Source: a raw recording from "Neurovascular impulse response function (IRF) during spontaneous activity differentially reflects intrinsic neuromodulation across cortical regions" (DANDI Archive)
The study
The authors image the dorsal cortex of awake, head-fixed mice through a wide-field microscope during spontaneous activity, and ask whether the coupling between neuronal activity and blood vessels depends on neuromodulation and arousal, and differs across cortical regions.

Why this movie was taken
It is one of many resting-state runs, in mice with a green sensor for either acetylcholine or norepinephrine; this excerpt was not chosen for its content. Female Thy1-jRGECO1a mouse, GRAB-ACh sensor, no stimulus. One hemisphere, front up, midline at left. Four simultaneous panels of the same field, brighter meaning more, left to right: neuronal calcium (jRGECO1a dF/F), acetylcholine (GRAB-ACh dF/F), total hemoglobin change (blood volume) and deoxyhemoglobin change. Single cells are not resolved; vessel outlines or dimming in panels 1-2 can be artefacts. 187 frames, 0 to 37.2 s, about 0.2 s apart (10 Hz, two averaged), lightly smoothed, fixed contrast per panel; black is outside the brain mask; spatial scale not recorded. Recorded alongside, not shown: pupil diameter (1.5 s means 0.22-0.35; 0.32 at the start, highest at 22.5-24 s) and whisking (low throughout, 0.04-0.12 of run maximum 1.00).

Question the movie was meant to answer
How do spontaneous calcium, acetylcholine and hemoglobin signals vary over time and across the cortex, and how do they relate to one another and to arousal?

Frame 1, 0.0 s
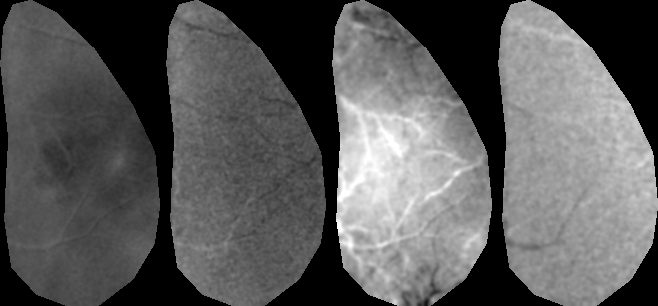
The system is the awake mouse cortex and its blood supply. Excitatory neurons carrying jRGECO1a report population calcium, which tracks firing. GRAB-ACh senses acetylcholine, released in cortex mainly by basal forebrain axons whose activity usually rises with arousal. Pial arteries feed the tissue and veins drain it. Active neurons, with interneurons and astrocytes, relax arteriolar smooth muscle, so in other studies blood volume rises about one to two seconds after activity and the extra oxygenated flow washes out deoxyhemoglobin. Acetylcholine can alter both firing and vessel tone. The experiment asks how tightly these signals follow one another without a stimulus, and whether region and arousal change that.

At the start, the vessels are already engaged: total hemoglobin is high across medial and central cortex and along branching surface vessels, but lower at the frontal and far posterior ends. Neuronal calcium is low to moderate, with a quieter medial patch and a small, more active lateral spot, so current firing does not match the blood-volume map. The dilation is probably a delayed response to earlier activity, or reflects arousal-related vascular drive; pupil diameter is toward the upper part of its range. Acetylcholine is fairly uniform and shows no local surge. Deoxyhemoglobin is nearly even, but lower along a posteromedial vessel, consistent with well-oxygenated blood passing through it.

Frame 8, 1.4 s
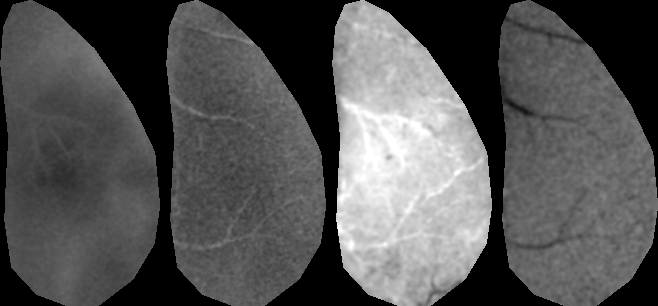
The cortex goes through a brief burst of activity, then a wave of blood inflow and oxygenation. By 0.2 s neurons are more active in small lateral and medial-posterior patches, and acetylcholine climbs over frontal cortex, peaking around 0.2-0.4 s. Both then subside, leaving a quiet medial patch of neurons by 1.2-1.4 s. After a slight dip at 0.2 s, blood volume rises across nearly the whole hemisphere by 0.8-1.0 s, including the previously low frontal cortex.

Deoxyhemoglobin falls later: tissue is lower by 0.8-1.0 s, while the large surface vessels, probably veins, still hold relatively more and drop below the tissue only by 1.2-1.4 s. That order fits oxygen-rich blood crossing the capillaries before draining. Because dilation spreads well beyond the calcium patches, a shared drive, perhaps neuromodulatory, probably contributes; one episode cannot separate it from earlier firing. Vessel outlines in the acetylcholine signal invert with deoxyhemoglobin, so residual blood absorption may exaggerate its decline.

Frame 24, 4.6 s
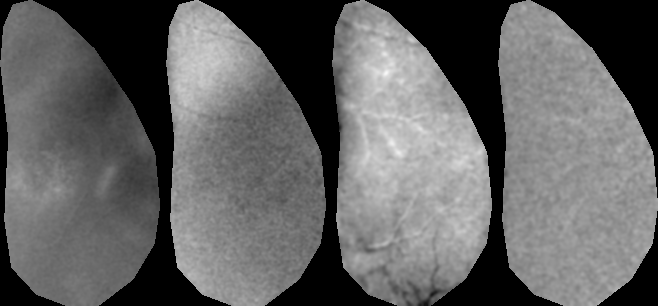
The inflow wave ends, and the cortex passes through one more brief shared burst before its activity becomes local. At 1.6-1.8 s frontal acetylcholine rises again and medial neurons leave their quiet state for about 0.2 s, yet blood volume falls rather than rises. By 2.0 s deoxyhemoglobin is back up almost everywhere and then stays nearly even, while blood volume declines and the pial arteries lose contrast, consistent with dilation relaxing and the excess oxygenated flow ending.

A lateral-posterior patch of neurons activates at 2.4-2.8 s. At 3.0 s a large lateral area, probably somatosensory, and a smaller medial patch fire. The medial patch fades within 0.2 s; the lateral area weakens, flares again at 3.6 s, and is joined by a milder frontal rise. By 4.6 s activity has shifted to a medial patch, a narrow lateral strip and posterior cortex.

Frontal acetylcholine is low from 2.6 s and stays mostly low while lateral and frontal neurons fire, then surges at 4.6 s over frontal cortex and along the midline, so release does not simply track local firing. Deoxyhemoglobin is flat and frontal blood volume is rising, so reduced blood absorption is an unlikely cause there.

Blood volume recovers slightly in frontal and lateral cortex by 4.6 s, about a second after calcium rose there, which suggests local coupling, although acetylcholine may contribute frontally.

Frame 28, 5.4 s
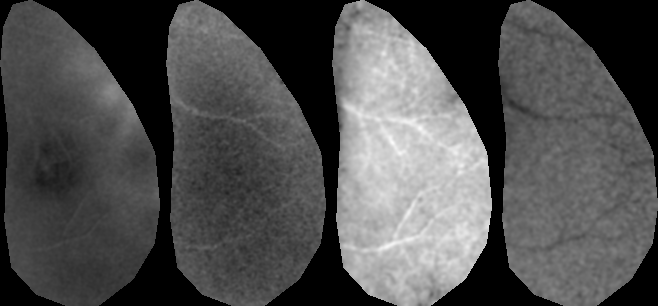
A second wave of inflow and oxygenation crosses the cortex as neuronal activity declines. Blood volume rises strongly between 4.8 and 5.2 s, reaching even the previously low posterior cortex, and tissue deoxyhemoglobin drops clearly by 5.2-5.4 s, again after the volume rise. Posterior neurons had just fired, most strongly at 4.8 s, so the late posterior filling could be locally coupled. Frontolateral cortex fills equally although its neurons were quiet until 5.2 s, so local coupling alone is unlikely to explain the whole wave; the frontal acetylcholine surge or slow spontaneous vasomotion could contribute.

Medial neurons switch from active to quiet by 5.0 s, and the lateral strip fades by 5.2 s, while a new frontolateral patch activates at 5.2-5.4 s. Frontal acetylcholine stays high to 5.0 s, then collapses within 0.4 s; vessel outlines there again invert as deoxyhemoglobin falls, so residual absorption may distort the drop.

The long trunks reaching toward the midline gain total hemoglobin but lose deoxyhemoglobin. Some vessels I earlier called arteries are therefore probably veins carrying oxygen-rich blood.

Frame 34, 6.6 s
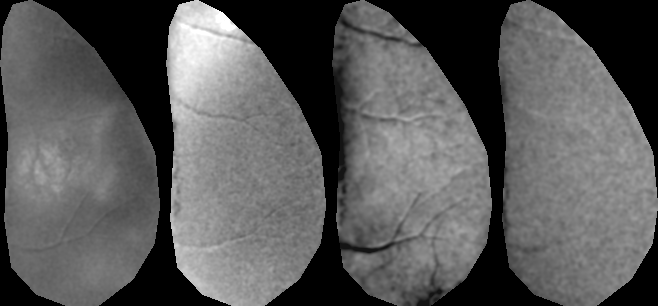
The second inflow wave washes through the veins and ends, and another burst of acetylcholine and medial firing follows. Blood volume is still high at 5.6-5.8 s while deoxyhemoglobin keeps falling in the large veins through about 6.0 s, after the early tissue drop, so oxygen-rich blood is probably draining late. Volume then drops quickly from 6.0 to 6.2 s, and deoxyhemoglobin is nearly even again by 6.4-6.6 s.

Activity moves from the frontolateral patch to a more posterior lateral area by 5.6 s, then fades. The quiet medial patch switches on at 6.2 s, weakens, and is active again at 6.6 s. Frontal acetylcholine surges from 6.2 s. Falling blood absorption may lift the whole signal, but the volume loss is too widespread to explain its frontal focus. Medial activation and acetylcholine also coincided at 4.6 s, hinting at a shared state change.

Paired light-dark vessel edges at 6.4 s suggest brain movement, so the dark trunks at 6.6 s are weak evidence of venous emptying.

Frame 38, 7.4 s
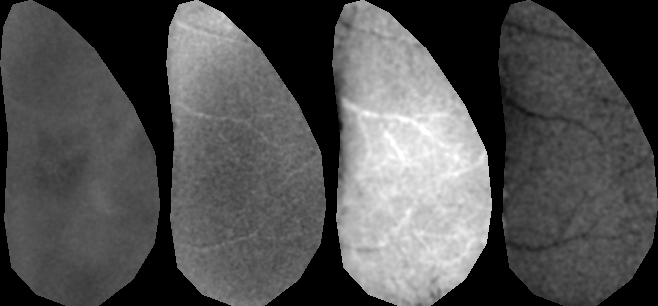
A third wave of inflow and oxygenation follows the burst of acetylcholine and medial firing. Blood volume starts rising by 6.8-7.0 s and is high across almost the whole hemisphere by 7.2-7.4 s. Tissue deoxyhemoglobin falls by 7.2 s, while the frontal trunk still holds relatively more; by 7.4 s the trunks have dropped below the tissue, repeating the capillary-then-vein order. A short oblique central vessel gains blood volume without a clear deoxyhemoglobin counterpart, so it is probably a dilating artery.

Medial neurons stay active to 7.0 s, weaken at 7.2 s and are quiet by 7.4 s, while the lateral strip stays active to 7.2 s. Frontal acetylcholine holds until 7.0 s, then declines as blood arrives. Absorption may exaggerate that decline, but the focal medial switch-off is harder to explain that way.

All three waves have followed a frontal acetylcholine rise within about a second, but the surge at 1.6-1.8 s, which came while vessels were already full, brought none. A shared brain-state drive looks more plausible than local firing alone, though timing does not show that acetylcholine causes dilation.

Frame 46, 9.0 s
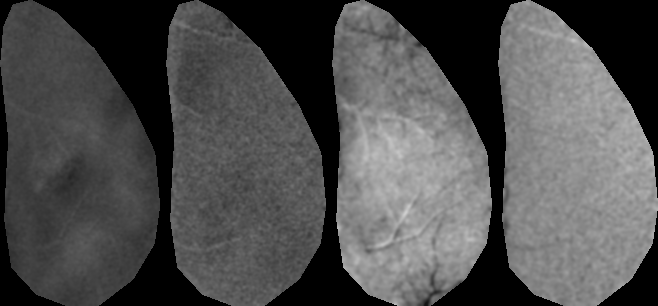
The third inflow wave peaks, drains and ends, after one more burst of medial firing and acetylcholine release. At 7.6 s the quiet medial neurons switch on strongly and frontal acetylcholine surges while blood volume is at its highest. More blood should absorb light and dim the sensors, so this repeated pairing supports a shared state change, although paired vessel edges suggest some brain movement.

Deoxyhemoglobin reaches its low at 7.6 s. Tissue then recovers while the large veins and a posterior oblique tributary stay low through 8.4 s, consistent with oxygen-rich blood still draining; both are nearly even by 8.8 s. Blood volume retreats first from the frontal cortex, then from the far posterior cortex, lingering centrally.

Medial firing fades by 8.0 s. Lateral neurons activate at 8.2-8.4 s, then calcium falls almost everywhere. By 9.0 s frontal acetylcholine is low too. No new inflow has followed the 7.6 s surge, as after 1.6 s, which weakens a simple acetylcholine-then-inflow pattern, unless already dilated vessels had little reserve.

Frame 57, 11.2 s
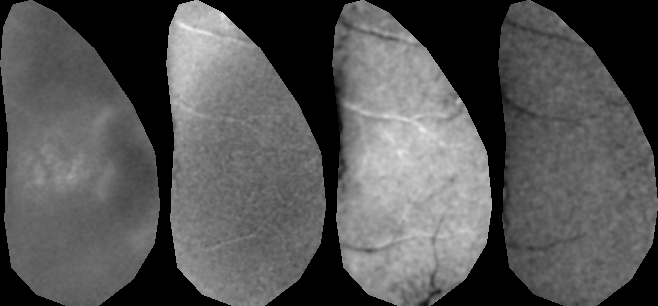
Blood flow falls below its recent level, then a fourth wave of inflow and oxygenation begins. As blood volume declines to a low near 9.8 s, deoxyhemoglobin rises in tissue and, more strongly, in the large veins, peaking around 9.8-10.2 s. Slower flow probably lets tissue extract more oxygen from each volume of blood. Volume recovers centrally from 10.0 s and almost everywhere by 10.4-10.8 s. Deoxyhemoglobin then falls in tissue by 10.4-10.6 s and drops further in the veins by 11.2 s, repeating the capillary-then-vein order.

Medial neurons and frontal acetylcholine rise together at 9.8 s, before this inflow, which partly restores the acetylcholine-then-inflow pattern. Medial neurons are quiet by 10.0 s and quietest at 10.4 s, as calcium runs low over most of the hemisphere and acetylcholine also dips. At 10.8 s the lateral strip and medial cortex activate as frontal acetylcholine surges again, and the medial patch is clearly active by 11.2 s. Changing absorption inverts the vessel outlines but does not readily explain that frontal focus.

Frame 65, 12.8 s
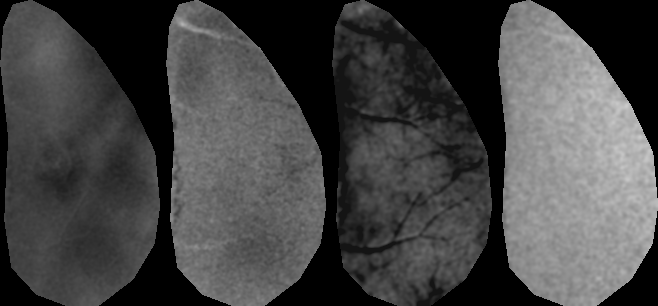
The fourth inflow wave drains and ends abruptly, leaving the hemisphere with less blood and more deoxyhemoglobin. Blood volume stays high through 12.0 s while the large veins lose deoxyhemoglobin, as in earlier washouts. Volume then collapses between 12.2 and 12.8 s, most strongly in frontal and lateral cortex. Tissue deoxyhemoglobin, lowest at 12.0 s, climbs from 12.2 s while the veins lag, and both are even by 12.8 s. Large trunks now show a deep volume loss without a matching deoxyhemoglobin deficit, so they have mainly lost oxygenated blood. Such a fast, widespread fall probably involves reduced arterial inflow under a shared vascular or systemic influence.

Medial neurons weaken at 11.4 s and are quiet from 11.6 s; a lateral patch activates at 12.0 s, with a brief posterior rise at 12.2 s, then both fade. Frontal acetylcholine peaks at 11.4 s, falls sharply by 11.8 s, and ends below its surroundings while frontal calcium rises mildly, so the two dissociate. As after 7.6 s, a surge during high blood volume brought no new inflow, again weakening a simple acetylcholine-then-inflow rule.

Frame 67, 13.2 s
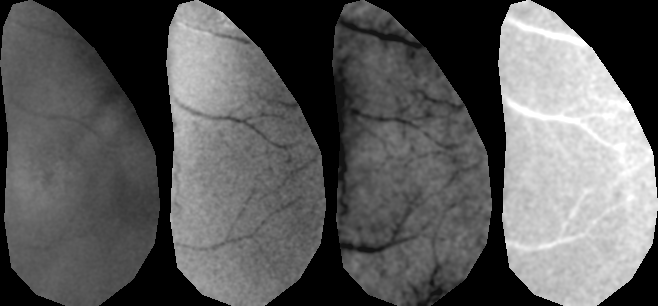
The cortex enters a low-flow phase and its blood loses oxygen, just as a new medial-firing and acetylcholine burst starts. Deoxyhemoglobin climbs in tissue and far more in the large veins, which stand out by 13.0 s and strengthen by 13.2 s while their total hemoglobin stays low. The veins therefore hold less blood but more of it is deoxygenated, probably because slower flow leaves tissue more time to extract oxygen, as near 9.8 s.

Lateral neurons fire briefly at 13.0 s, with a weaker band reaching frontal cortex, and mostly subside by 13.2 s as the quiet medial patch switches on. Frontal acetylcholine is still low at 13.0 s, then surges with that medial activation. Rising deoxyhemoglobin should dim the sensor, so absorption does not explain the surge.

Frontal and lateral blood volume already recovers slightly by 13.0 s, so this surge cannot have started that. With vessels now at low volume, the limited-reserve idea predicts a clear inflow next.

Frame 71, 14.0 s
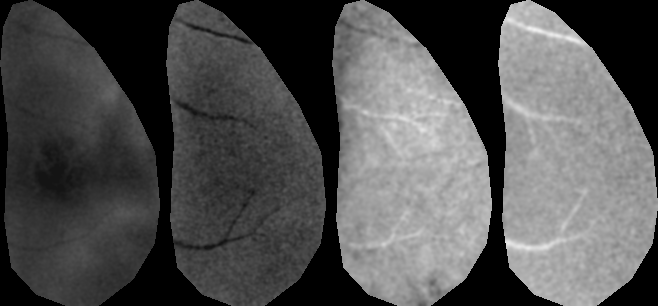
A fifth wave of inflow restores cortical blood volume and begins flushing deoxygenated blood from the veins, while neurons across the hemisphere fall quiet. Volume rises steeply from 13.2 to 13.6 s and then holds near its average, except in the far posterior vessels. Deoxyhemoglobin is still high in tissue and veins at 13.4 s, then falls. The lateral venous branches fade first, while the trunks near the midline still hold deoxygenated blood at 14.0 s. That sequence fits fresh blood entering through the capillaries and pushing older blood toward midline drainage.

The inflow meets my limited-reserve prediction, but volume was already recovering before the acetylcholine surge, and its steep rise came within about 0.2-0.4 s. A shared drive or vascular rebound therefore seems likelier than acetylcholine alone.

Calcium falls below its usual level over nearly the whole hemisphere at 13.4-13.6 s, deepest medially, so the inflow arrives in quiet cortex. The medial patch stays quiet, while frontolateral and lateral-posterior activity recovers mildly by 14.0 s. Frontal acetylcholine shrinks toward the midline by 13.6 s and is gone by 13.8 s; incoming blood may exaggerate that decline.

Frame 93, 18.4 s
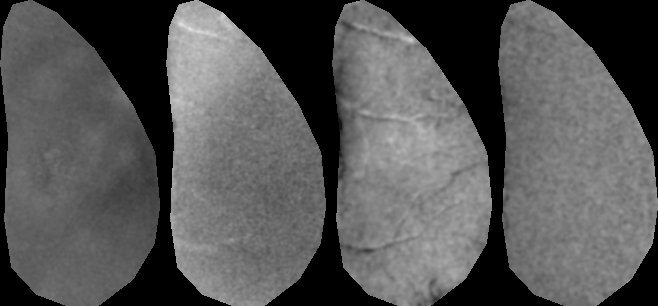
The cortex passes through a low-oxygen phase, and acetylcholine and medial neurons burst three times around it. At 14.6-14.8 s medial neurons switch on with a frontal-midline acetylcholine surge while blood volume dips; by 15.4 s both signals are down and volume is back to average. At 16.2-16.6 s lateral neurons fire, with a weaker frontomedial rise, but frontal acetylcholine is below its surroundings, so frontal firing does not need a surge.

Deoxyhemoglobin rises across the tissue from 16.4 s as volume falls, and by 17.2-17.4 s the veins stand out, consistent with slow flow and delayed drainage. At 17.2 s frontal acetylcholine jumps while medial neurons rise partly from their low, and within 0.4 s acetylcholine is fading and calcium is low across most of the hemisphere. Volume rises and deoxyhemoglobin clears from tissue over the next second, the midline veins last. This inflow, like that at 13.2 s, started from low volume.

At 18.4 s medial neurons and frontal acetylcholine rise together again. Deoxyhemoglobin is then only slightly below its usual level, a little lower medially, and total volume is moderate. Lower absorption may brighten both sensors, but not explain their regional patterns.

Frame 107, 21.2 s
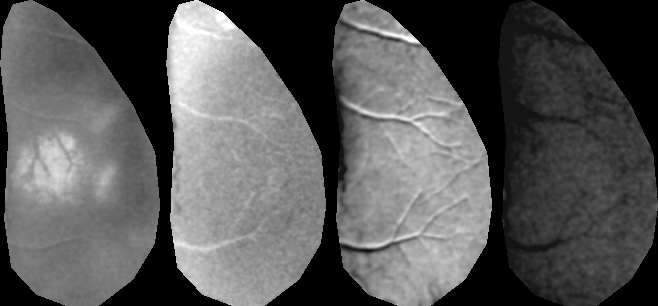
The cortex enters a strong oxygenation episode as medial firing and acetylcholine surge together. After the 18.4 s burst, medial neurons go quiet by 18.8 s; frontal acetylcholine rises briefly again at 19.0 s, then falls to a low at 19.8 s while frontomedial and lateral neurons fire, another dissociation. At 20.0 s acetylcholine rebounds frontally as medial neurons begin firing, with blood volume at its low; medial firing lapses at 20.4-20.6 s and returns at 20.8 s, when inflow is clear. By 21.2 s the medial patch is intensely active and acetylcholine is high across the hemisphere, strongest frontally. Lower absorption may exaggerate that breadth, but not its frontal focus.

Deoxyhemoglobin falls in tissue by 20.6-20.8 s, then plunges everywhere, most deeply in frontal cortex and the midline-draining veins, to about the depth reached at 7.6 s. Tissue volume has already eased by 21.2 s, so faster flow probably contributes; paired vessel edges suggest movement. The recorded pupil peaks later, at 22.5-24 s. In other mice sitting still, cholinergic axon activity precedes pupil dilation (PMC5105162), so rising arousal may drive all these signals.

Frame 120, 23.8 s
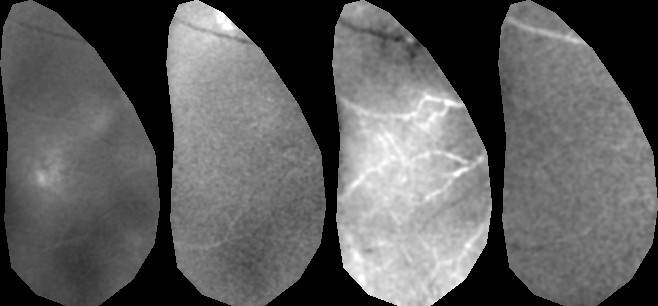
Medial neurons, probably in hindlimb or trunk somatosensory cortex, build to by far the strongest activation so far, and the central arteries then dilate. Medial calcium stays near its maximum from 21.4 to 22.8 s, peaking at 22.0 s, then shrinks to a small remnant by 23.8 s. Much of the hemisphere joins: posterior neurons reach about 6% at 22.0-22.2 s, with a smaller rise frontolaterally. Branching central vessels gain blood volume from 22.4 s and stand out by 23.0 s without a matching deoxyhemoglobin rise. They include the short vessel I called an artery at 7.4 s, supporting that reading. The delay fits neurovascular coupling, and the later filling of posterior cortex, by 23.8 s, also follows firing there.

Frontal cortex instead loses blood from 22.0 s, and its large vein later carries relatively more deoxyhemoglobin, suggesting reduced flow. Acetylcholine stays high there through 23.6 s, so release does not guarantee local inflow; blood loss may brighten the sensor, but the focus came first. The pupil is near its maximum, fitting an aroused state.

Tissue deoxyhemoglobin recovers only partly by 22.4-23.0 s, dips again near 23.4 s, and nears its usual level with the midline-draining veins by 23.8 s.

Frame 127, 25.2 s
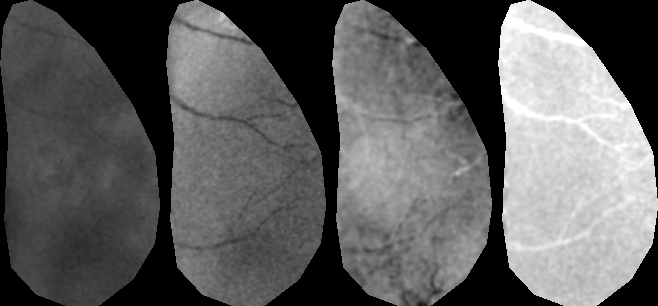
The large inflow collapses, and the blood left in the cortex loses oxygen. Blood volume peaks with the central arteries wide at 24.0 s, then falls until 25.0 s, and the arteries fade back to a short lateral stem. Deoxyhemoglobin stays nearly even until 24.4 s, then climbs in tissue and surges by 25.2 s, most of all in the large veins, although they contain no extra total hemoglobin. Arterioles have therefore probably reconstricted, and slower flow lets tissue extract more oxygen. Medial-central tissue, around the patch that fired so strongly at 22.0 s, keeps the most blood, suggesting local coupling on top of a hemisphere-wide swing.

Medial neurons are quiet by 24.0 s, with mild lateral activity at 24.2-24.4 s, then fire briefly at 25.0 s. Frontal acetylcholine fades by 24.4 s and surges with that burst, declining only partly by 25.2 s. Frontal blood volume was already low at 24.8 s without a surge, so reduced absorption is an unlikely cause. Volume rises only slightly by 25.2 s.

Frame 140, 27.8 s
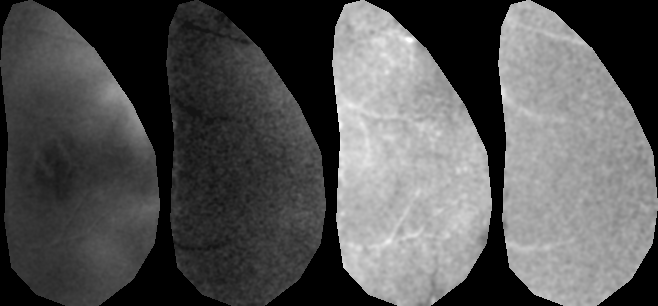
Blood returns to the cortex in two steps and flushes out the deoxygenated blood. Volume recovers to average by 25.8-26.0 s, soon after the 25.0 s acetylcholine burst, with far posterior vessels still low. Deoxyhemoglobin peaks at 25.4 s and falls only about halfway by 26.4 s, the midline-draining trunks holding most, then stays raised until 27.4 s, suggesting that this first inflow was weak. Volume then rises across nearly the whole hemisphere at 27.4-27.6 s and deoxyhemoglobin falls clearly by 27.8 s.

Medial neurons are quiet except for a brief rise at 27.2 s. Frontal and lateral neurons build strong activity at 26.2-26.8 s, reaching lateral-posterior cortex by 27.0 s; calcium nearly vanishes everywhere at 27.4 s, then resumes frontolaterally and laterally. Frontal volume rises about a second after frontal firing began, fitting local coupling, but the mostly quiet medial cortex fills too, so a shared drive probably contributes.

Frontal acetylcholine is low, most of all near the midline, through 27.0 s while frontal neurons fire, again dissociating the two. At 27.2 s it jumps from its low as medial and posterior neurons rise, just before the second inflow, which again starts from low-to-average volume. The broader dimming at 27.8 s may partly reflect absorption by added blood.

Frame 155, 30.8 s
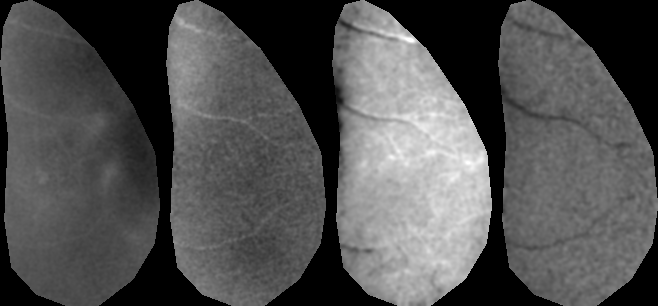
Arteries in lateral and posterior cortex constrict, then reopen in one of the largest inflows so far. From 28.6 to 29.2 s blood volume falls, and branching lateral and far posterior vessels lose total hemoglobin without a matching deoxyhemoglobin change, so they are probably narrowing arteries. Deoxyhemoglobin then climbs in tissue and, by 29.4-30.0 s, in the large veins, fitting slow flow.

A lateral-posterior patch fires at 28.2-28.4 s, and lateral neurons are strongly active from 28.8 to 29.6 s while frontal acetylcholine stays low. At 29.8 s medial neurons and frontal-midline acetylcholine surge together, despite deoxyhemoglobin that should dim the sensor. Both are down by 30.4 s, and calcium is low over nearly the whole hemisphere at 30.4-30.6 s, when volume is highest.

That inflow is greatest in lateral and central arteries, including territory that had just constricted, about 1.4 s after lateral firing began. Its location fits local coupling better than the acetylcholine map, although its hemisphere-wide reach again suggests a shared drive or rebound. By 30.8 s deoxyhemoglobin has dropped in tissue and further in the veins as frontal acetylcholine and medial calcium partly recover; paired edges on the frontal trunk suggest movement.

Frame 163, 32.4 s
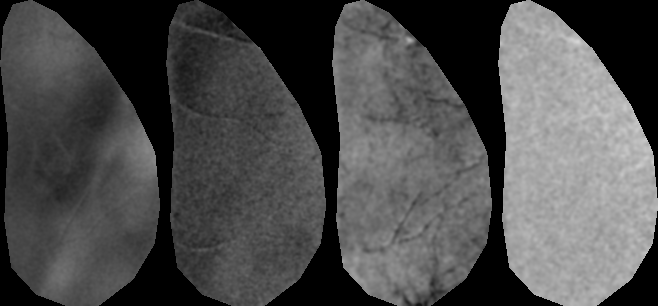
The large inflow drains and reverses, as arteries probably narrow while veins are still carrying oxygen-rich blood. Far posterior branching vessels lose total hemoglobin from 31.0 to 31.4 s, just as the posterior oblique tributary gains it with low deoxyhemoglobin. Frontolateral branches follow by 31.6-31.8 s, without a matching deoxyhemoglobin pattern, and by 32.4 s the loss covers most of the hemisphere, deepest frontolaterally. Deoxyhemoglobin stays low until 31.6 s, then climbs everywhere by 32.2-32.4 s, fitting slower flow; veins do not yet stand out. Paired vessel edges at 32.2 s suggest movement.

Frontolateral neurons fire at 31.2-31.6 s, yet their territory loses blood, so a shared constriction probably overrides or precedes any local dilation. Medial neurons stay quiet. After a lull at 31.8 s, frontal and lateral neurons fire abruptly at 32.0 s, posterior cortex joins at 32.2 s, and the frontal part weakens by 32.4 s. Frontal acetylcholine falls by 31.4 s and is lowest there as frontal neurons fire, another dissociation; the fall began before deoxyhemoglobin rose and as blood volume declined, so absorption does not readily explain it.

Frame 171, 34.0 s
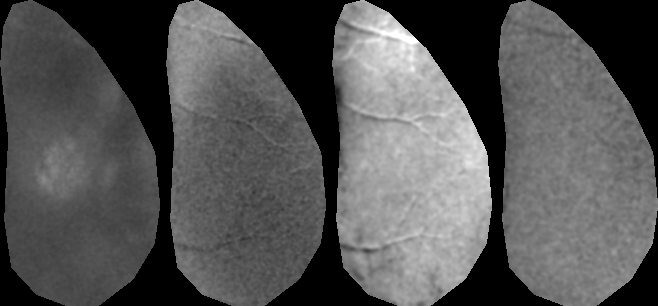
Low flow gives way to fresh inflow, most conspicuous in frontal cortex. Deoxyhemoglobin rises through 33.2 s and fills the large veins by 32.8-33.4 s, fitting slow flow and continued oxygen extraction. Frontal and lateral neurons fire strongly at 32.8-33.0 s, then nearly fall silent by 33.2-33.4 s. Volume starts to recover by 32.8-33.0 s, then rises steeply over the whole hemisphere by 33.4 s, when small frontal branches, probably arteries, stand out. That frontal focus, about a second after local firing built, fits local coupling within a broader shared drive or rebound.

Frontal-midline acetylcholine jumps from its low at 33.0 s to a surge at 33.2 s, despite high deoxyhemoglobin. It follows the first recovery of volume, so it cannot have started it, but it coincides with the steep phase and may add to it. Medial neurons rise only partly from their low at 33.2 s and fire clearly at 34.0 s, when acetylcholine is raised again, so the two move together but in unequal proportion.

Tissue deoxyhemoglobin falls by 33.6-33.8 s while the posterior trunk still holds more, repeating the washout order; by 34.0 s both are low. Paired trunk edges then suggest movement.

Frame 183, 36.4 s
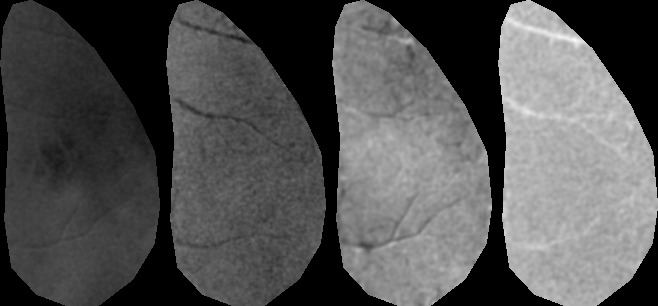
The latest inflow peaks, drains and gives way to slow flow, despite another strong medial-firing and acetylcholine burst. Blood volume is highest at 34.4-34.6 s. It then falls at 34.8 s in frontal, frontolateral and far posterior cortex together, where branches, probably arteries, lose blood, and frontolateral tissue loses most by 36.0-36.2 s. Deoxyhemoglobin is lowest at 34.8-35.0 s, most deeply in the large veins, then climbs, and by 36.4 s the veins stand out, fitting reduced arterial inflow and greater oxygen extraction.

Medial neurons, active at 34.2 s and quiet by 34.6-34.8 s, fire intensely at 35.2 s. Acetylcholine rises broadly from 35.0 s, strongest frontally, when deoxyhemoglobin is almost the same as at 34.8 s, so deoxyhemoglobin loss does not explain the surge. No hemisphere-wide inflow above the average level has followed by 36.4 s, as after 7.6 and 11.4 s, again arguing that acetylcholine alone does not set inflow. Medial-central tissue nevertheless keeps the most blood, consistent with local coupling opposing a shared decline.

Medial neurons are silent by 35.6 s; lateral-posterior activity persists to 36.0-36.2 s, then fades.

